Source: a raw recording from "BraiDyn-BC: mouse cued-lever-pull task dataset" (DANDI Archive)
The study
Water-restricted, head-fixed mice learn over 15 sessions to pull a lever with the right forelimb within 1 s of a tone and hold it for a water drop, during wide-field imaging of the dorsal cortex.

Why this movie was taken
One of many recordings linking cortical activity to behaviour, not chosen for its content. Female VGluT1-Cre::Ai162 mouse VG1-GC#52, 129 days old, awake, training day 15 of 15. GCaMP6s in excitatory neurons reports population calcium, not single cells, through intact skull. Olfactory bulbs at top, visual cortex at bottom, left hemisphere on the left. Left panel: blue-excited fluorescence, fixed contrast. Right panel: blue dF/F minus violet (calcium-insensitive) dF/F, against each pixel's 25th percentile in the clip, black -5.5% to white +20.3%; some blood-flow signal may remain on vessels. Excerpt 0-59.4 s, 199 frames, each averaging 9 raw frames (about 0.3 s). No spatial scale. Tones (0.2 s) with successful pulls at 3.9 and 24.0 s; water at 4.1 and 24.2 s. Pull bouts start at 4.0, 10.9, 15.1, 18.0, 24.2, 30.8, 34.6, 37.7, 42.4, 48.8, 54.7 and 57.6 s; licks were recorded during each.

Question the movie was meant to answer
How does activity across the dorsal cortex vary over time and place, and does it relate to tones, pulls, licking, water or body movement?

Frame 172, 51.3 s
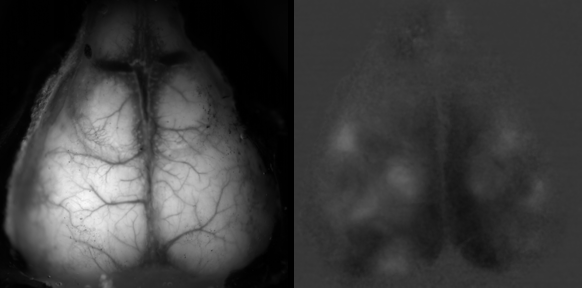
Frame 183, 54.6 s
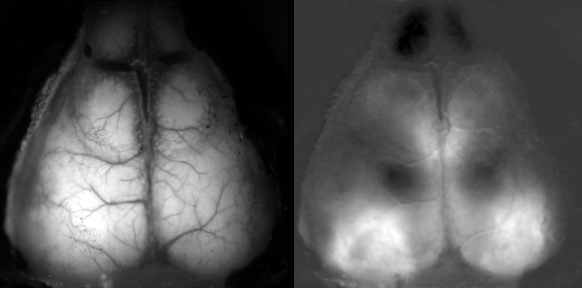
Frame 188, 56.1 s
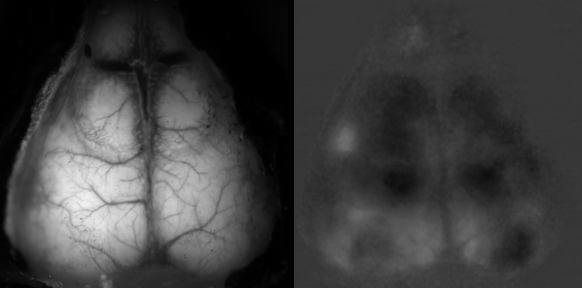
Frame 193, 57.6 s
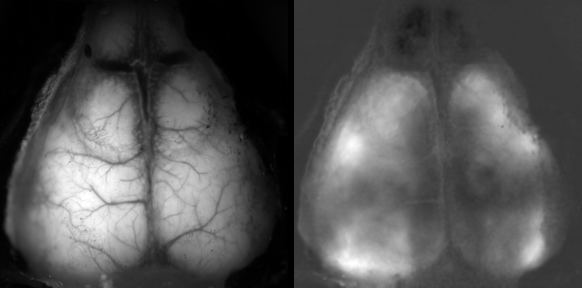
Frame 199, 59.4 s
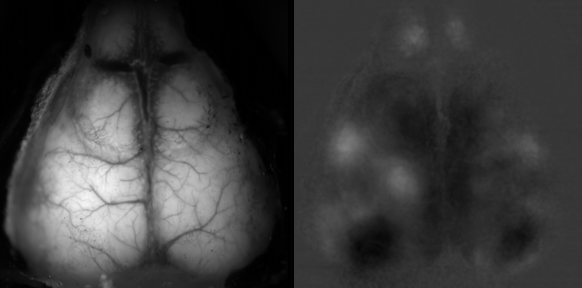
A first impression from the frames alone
Two consecutive unrewarded pulls begin with nearly opposite frontal patterns. Seen: at 54.6 s a medial frontal/cingulate strip and visual cortex are bright while lateral frontal cortex is modest. At 57.6 s lateral frontal and the left mouth/face patch are bright while the medial strip is dim. Visual cortex flares and limb cortex lags both times. Inference: the same logged action can start from a medial, arousal- or decision-like network or from a lateral, orofacial/motor one, so averaging over pulls would mix two modes. The frames may overlap pull onset, so this could instead be two phases of one sequence.

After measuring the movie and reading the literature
Two lever pulls begin with opposite frontal patterns
Two lever pulls three seconds apart started with opposite patterns across one mouse's frontal cortex, but most of 59 pulls in five recordings lay in between and did not split into two groups, so this looks like two extremes of ordinary variation rather than two ways of launching a pull.

Tests that matter most could not be run: raw 30 Hz maps over all sessions, and face and pupil video. What follows concerns one pair of pulls, compared with 59 pulls in five task movies from four mice.

Three seconds apart, this mouse pulled the lever twice without reward, and its frontal cortex began in opposite patterns. At the 54.7 s pull, cortex beside the midline reached about 11% and lateral frontal cortex about 3%. At the 57.6 s pull, lateral frontal cortex reached about 11%, the left mouth/face patch 17%, and medial cortex under 3%. The frontal maps correlate at -0.82 while posterior maps agree at 0.59. The first reader saw correctly, with one qualification: both regions rise in both pulls, and medial cortex looks dim at 57.6 s partly because it started lower.

Processing did not make it. Uncorrected blue fluorescence shows it, shifts are at most 0.04 pixel, and the signal is diffuse and bilateral, though vessel edges also brighten. One sequence sampled at different phases is unlikely: sliding the first pull by up to 0.9 s never yields the second's lateral excess. But medial signal can halve within one bin, so a very brief medial phase is not excluded.

Two launch modes are not supported. Of 59 pulls, 10 were medial-leading, 8 lateral-leading and 41 between; a single distribution fits better than two. Both kinds occurred in only 2 of 4 other task movies. Pulls in those four were not significantly more extreme than frames away from pulls (P = 0.099-0.72). In the main movie they were (P = 0.004), against my reading, but not without the two selected pulls (P = 0.22). In the same mouse at rest, maps resembling each pattern appeared away from the only logged pull (r = 0.90 and 0.84, above random smooth maps at P = 0.003 and 0.033); those events were smaller, and other task frames often find matches near 0.75.

The best reading is therefore graded variation of which these pulls are extremes. Its cause is unknown. Movement or arousal is an inference; licking, pull length, baseline and body movement did not predict the pattern over 12 pulls. The practical caution that averages mix different single-pull patterns stands, for these movies.

The source paper describes pull-aligned activity for one session, without comparing single pulls in the text read. Nearest opened work studies variance around self-initiated pulls and recurring motifs around forepaw movement. This is a new, vivid case of a known kind.

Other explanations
(a) Two discrete initiation modes: for, 2 clean pulls with r = -0.82 and the main movie's P = 0.004; against, 41 of 59 pulls between and no second component. With 59 pulls pooled over mice, weak or mouse-specific clustering cannot be excluded. About 0.1. (b) One medial-then-lateral sequence at different phase: for, the cued 24.2 s pull goes medial then lateral, late maps of the two pulls partly converge, and medial does rise 6% in the onset bin of the 57.6 s pull. Against, shifting pull 1 by up to 0.9 s never takes the contrast below -2.0 versus -8.5 in pull 2, and in pull 2 lateral rises before medial (3.1 vs 1.8% in frame 192). However medial signal can halve in one bin (10.6 to 5.2 after frame 185), so a brief medial phase inside one 0.3 s bin is unlikely but not excluded; needs 30 Hz data. About 0.12. (c) Blood-flow, sinus or motion artefact: for, vessel edges and sinus brighten at many pulls; against, raw blue agrees, tiny shift, diffuse bilateral signal off the sinus. Violet trace not separately available. About 0.05. (d) Medial start is a decision or arousal signal: untestable here; medial-leading in 5 of 12 main pulls, including the cued one at 24.2 s. Remaining probability: none of these or a mixture.

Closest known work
Nearest: PMC9671502 (opened, passages): self-initiated lever pulls under widefield imaging; pre-pull averages become stereotyped, single-trial variance changes before the pull, body-movement controls. Same action and method; in the passages read it does not describe medial- versus lateral-leading maps. Left as new here: one vivid pair of opposite onsets and a count of 10 medial, 8 lateral and 41 intermediate among 59 pulls. PMC12871110 (opened, passages): 17 recurring cortex-wide motifs, some linked to the second before spontaneous forepaw movement, including a lateral-to-medial somatosensory/motor wave; no trained pull. PMC10120783 (opened, passages): M2 connectivity differs between spontaneous and motorised locomotion; compares conditions, not single events. PMC12307678 (source, opened): averages in one session. PMC11136495 (abstract only): brain samples a broad repertoire of activation motifs. Musall et al. 2019, PMC6768091 (not in the collection): title only, a lead.

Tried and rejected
Corrections to my first version: (i) its contrast took the largest of three bins, which pushes values away from zero; a check uses a plain mean, and 'both kinds in 4 of 4 movies' becomes 2 of 4. (ii) Its random-frame null included pulls; frames away from pulls give P = 0.004 in main. (iii) I had called main-movie look-alikes at 48.0, 31.8 and 19.5 s pull-free; they lie within about 1 s of a logged bout, so I withdraw them. (iv) A rest match to the 54.6 s map at 25.5 s (r = 0.80) falls below 0.7 with the baseline used in a check, so it is dropped. Behaviour versus contrast: no relation. A check failed on panel width; checks used a right-panel start 3 px off, checks the correct one, with the same result. Output for rec_16130699 in a check was cut; see checks. A check was a wrong paper id.

